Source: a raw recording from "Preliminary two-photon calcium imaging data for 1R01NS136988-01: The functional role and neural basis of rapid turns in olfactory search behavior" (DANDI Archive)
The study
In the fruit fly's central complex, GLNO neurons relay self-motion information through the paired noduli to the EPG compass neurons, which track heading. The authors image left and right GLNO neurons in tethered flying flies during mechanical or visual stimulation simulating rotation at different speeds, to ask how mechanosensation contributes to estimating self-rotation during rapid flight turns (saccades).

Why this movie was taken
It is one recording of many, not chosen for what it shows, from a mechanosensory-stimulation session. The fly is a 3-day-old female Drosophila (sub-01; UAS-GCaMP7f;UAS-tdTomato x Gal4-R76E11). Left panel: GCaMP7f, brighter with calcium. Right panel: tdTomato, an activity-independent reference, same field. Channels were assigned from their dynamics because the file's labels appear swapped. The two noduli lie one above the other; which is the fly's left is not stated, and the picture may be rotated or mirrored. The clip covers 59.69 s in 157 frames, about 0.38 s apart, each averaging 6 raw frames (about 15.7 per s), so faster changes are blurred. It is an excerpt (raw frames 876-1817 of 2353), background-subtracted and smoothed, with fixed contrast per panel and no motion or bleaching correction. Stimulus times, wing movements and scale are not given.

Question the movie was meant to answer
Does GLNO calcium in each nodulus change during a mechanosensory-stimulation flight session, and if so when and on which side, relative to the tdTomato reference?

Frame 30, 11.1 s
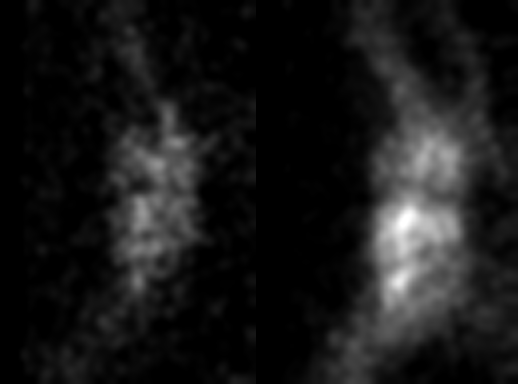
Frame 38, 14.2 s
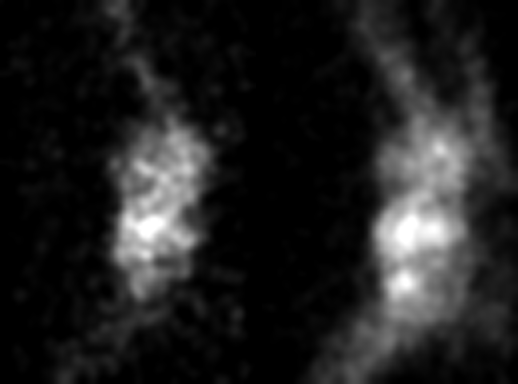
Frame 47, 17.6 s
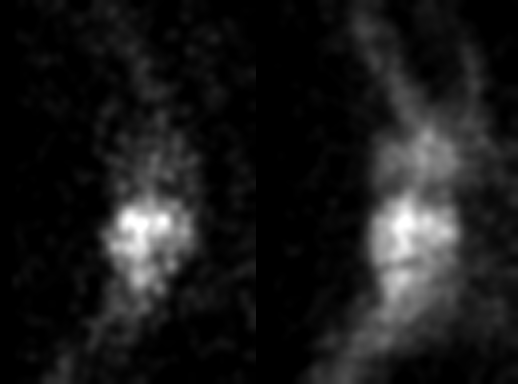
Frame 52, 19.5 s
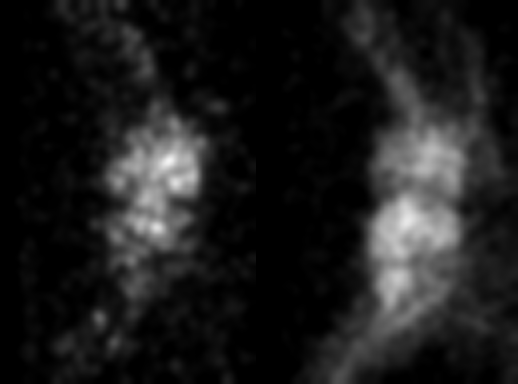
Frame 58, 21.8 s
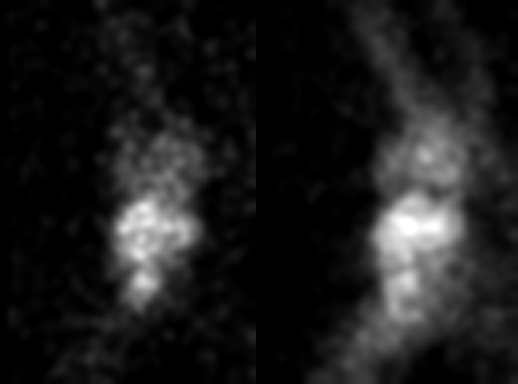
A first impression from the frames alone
GLNO populations on both sides are recruited together, so the code is not a strict seesaw. Seen: both terminal fields are bright at 14.2 and 16.8 s with a dip between, and again at 9.9, 38.3, 46.7, 57.4-57.8 and 59.7 s. At 14.2, 38.3 and 57.4 s the joint rise takes one frame from a state where the lower nodulus was weak, so leftover calcium in the lower terminals cannot explain it. Earlier measurements in the notes put joint high activity at about an eighth of the time in this fly but 1-3% in three others. Inference: a common drive (flight effort, forward airflow, arousal, or a stimulus without rotation) adds to the turn-related difference, so the sum of the two sides may carry information separate from rotation. Alternation faster than the 0.38 s average, or optical spread between adjacent noduli, remains possible.

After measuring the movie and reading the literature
Left and right turn-signal neurons sometimes glow together
In one flying fly, the left and right neuron groups thought to report turning usually take turns, but in 20 of 157 time points both glowed above half their range; three clearly different flies did this in only 2 to 4 of 157, and fast switching blurred by the calcium dye has not been ruled out.

GLNO neurons carry self-motion signals to the fly's compass through two noduli, and the simple expectation is a seesaw. The first reader said both sides are sometimes bright together. In the averaged frames this is right: 20 of 157 exceed half-range on both sides, in 10 episodes. At 14.2-14.9 s both stand at 0.85-0.96 for three frames.

What could not be settled comes first. Each frame averages six raw frames, and the raw 15.7 Hz frames, wing movements, airflow and stimulus times are not available. A strictly exclusive switch seen through a linear indicator cannot give the observed joint brightness. Through a saturating indicator it can: 10 of 900 simulated settings match all nine measures, including decay speed and correlation, and all ten need strong saturation. The roughly threefold fluorescence range makes that less likely but does not exclude it. The calcium signal is therefore not a strict seesaw; whether the underlying activity is remains open.

Simple optics do not explain it. When the lower nodulus is bright the upper is usually dark. The two incoming tracts, far from the border, are both raised in 55% of joint frames against 11% of one-sided frames, although only 5 of 10 episodes pass in both tracts one by one. The bleed-corrected reference does not follow the summed calcium.

'Recruited together' by a common drive is not supported. The sides are negatively correlated (r = -0.34), opposite steps outnumber co-rises 29 to 6, and joint time is lower than two independent signals would give (12.7% against 18.7%). In two of the three highlighted onsets the upper side was already on. Incomplete opposition is enough.

The finding belongs to one probable animal. The same fly's second movie gives 11.5%. A visual-session movie listed as sub-15 gives 8.3%, but its fine tdTomato pattern matches this fly at r = 0.957, against 0.936 for the known same-fly pair and 0.57-0.58 for the three other flies. I infer, without proof, that sub-01 and sub-15 are the same animal. The other three flies give 1.3-2.5%, as a blurred seesaw would; 0 of 3 repeat it. With the tdTomato ratio their values rise to 2.5-5.7%.

The archive record reports no result. The nearest paper opened, on P-EN cells in walking flies, reports flip-flop between noduli with overlapping tuning and a roughly constant total. Left as new is near-maximal calcium on both sides in GLNO during flight, in one probable fly, cause untested.

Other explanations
1. Strict or near-strict alternation blurred by the 6-frame average and a slow, saturating indicator: about 35%. For: fits all nine measures in 10 of 900 parameter sets, the best within 1.1 SD. Against: needs strong saturation, while the fluorescence range is only about 3-fold, which seems small for saturated GCaMP7f (established knowledge, weakened by unknown background); linear versions fail; other flies with the same indicator and a similar range show no such overlap, though they may switch more slowly.
2. Common drive (effort, airflow, arousal) added to the turn difference: about 15%. For: same-sign second component, 20-24% of variance in sub-01; 5-frame joint episode from low at 47.8 s in rec_16171126. Against: joint time below chance, 6 co-rises against 29 opposite steps. A same-sign component also arises from unequal opposed signals.
3. Optical spread, motion, focus: under 5%.
Overlapping question, why this fly differs: extra labelled cells, expression, imaging plane or behaviour; untested. An extra tract is visible at its upper right.

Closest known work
Nearest: PMC5440168 (opened), Turner-Evans 2017. P-EN cells, the targets of GLNO, imaged in the same noduli in walking flies, 'flip-flop' with turns; the left-right difference tracks rotation, activity is largely indifferent to forward speed, tuning of the two sides overlaps around zero rotation, and the total is roughly constant. Same: opponent signals with overlap. Left as new: GLNO rather than P-EN, flight, and near-maximal calcium on both sides with a varying sum, in one probable fly. 
PMC9477501 (opened), connectome: four GLNO cells in all, feeding P-ENs; no activity data. 
PMC7793622 (opened) and PMC10705278 (opened): LNa/LNOa nodulus inputs tuned to airflow direction; different cell type, not rotation. 
PMC10354172 (opened): reviews bee TN nodulus inputs as four translation channels; co-activity of two sides in forward motion is our inference. 
A direct physiological study of GLNO is recalled from memory (a preprint on visuomotor competition) but was not found; it may already contain this.

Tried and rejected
Rejected: optical spread; motion and focus; exclusive switching with a linear indicator, with or without variable bursts. Not rejected: exclusive switching with a saturating indicator; this reverses the first draft's view. Excess coupling over independence: looked for, not found. Periodic stimulus in sum or difference: none consistent. GCaMP/tdTomato ratio: not used for final numbers because red carries green bleed-through; it gives 14.0% joint here and 2.5-5.7% in the three other flies, so the contrast between flies is smaller with it. Sub-15 as an independent replicate: not counted after image matching.

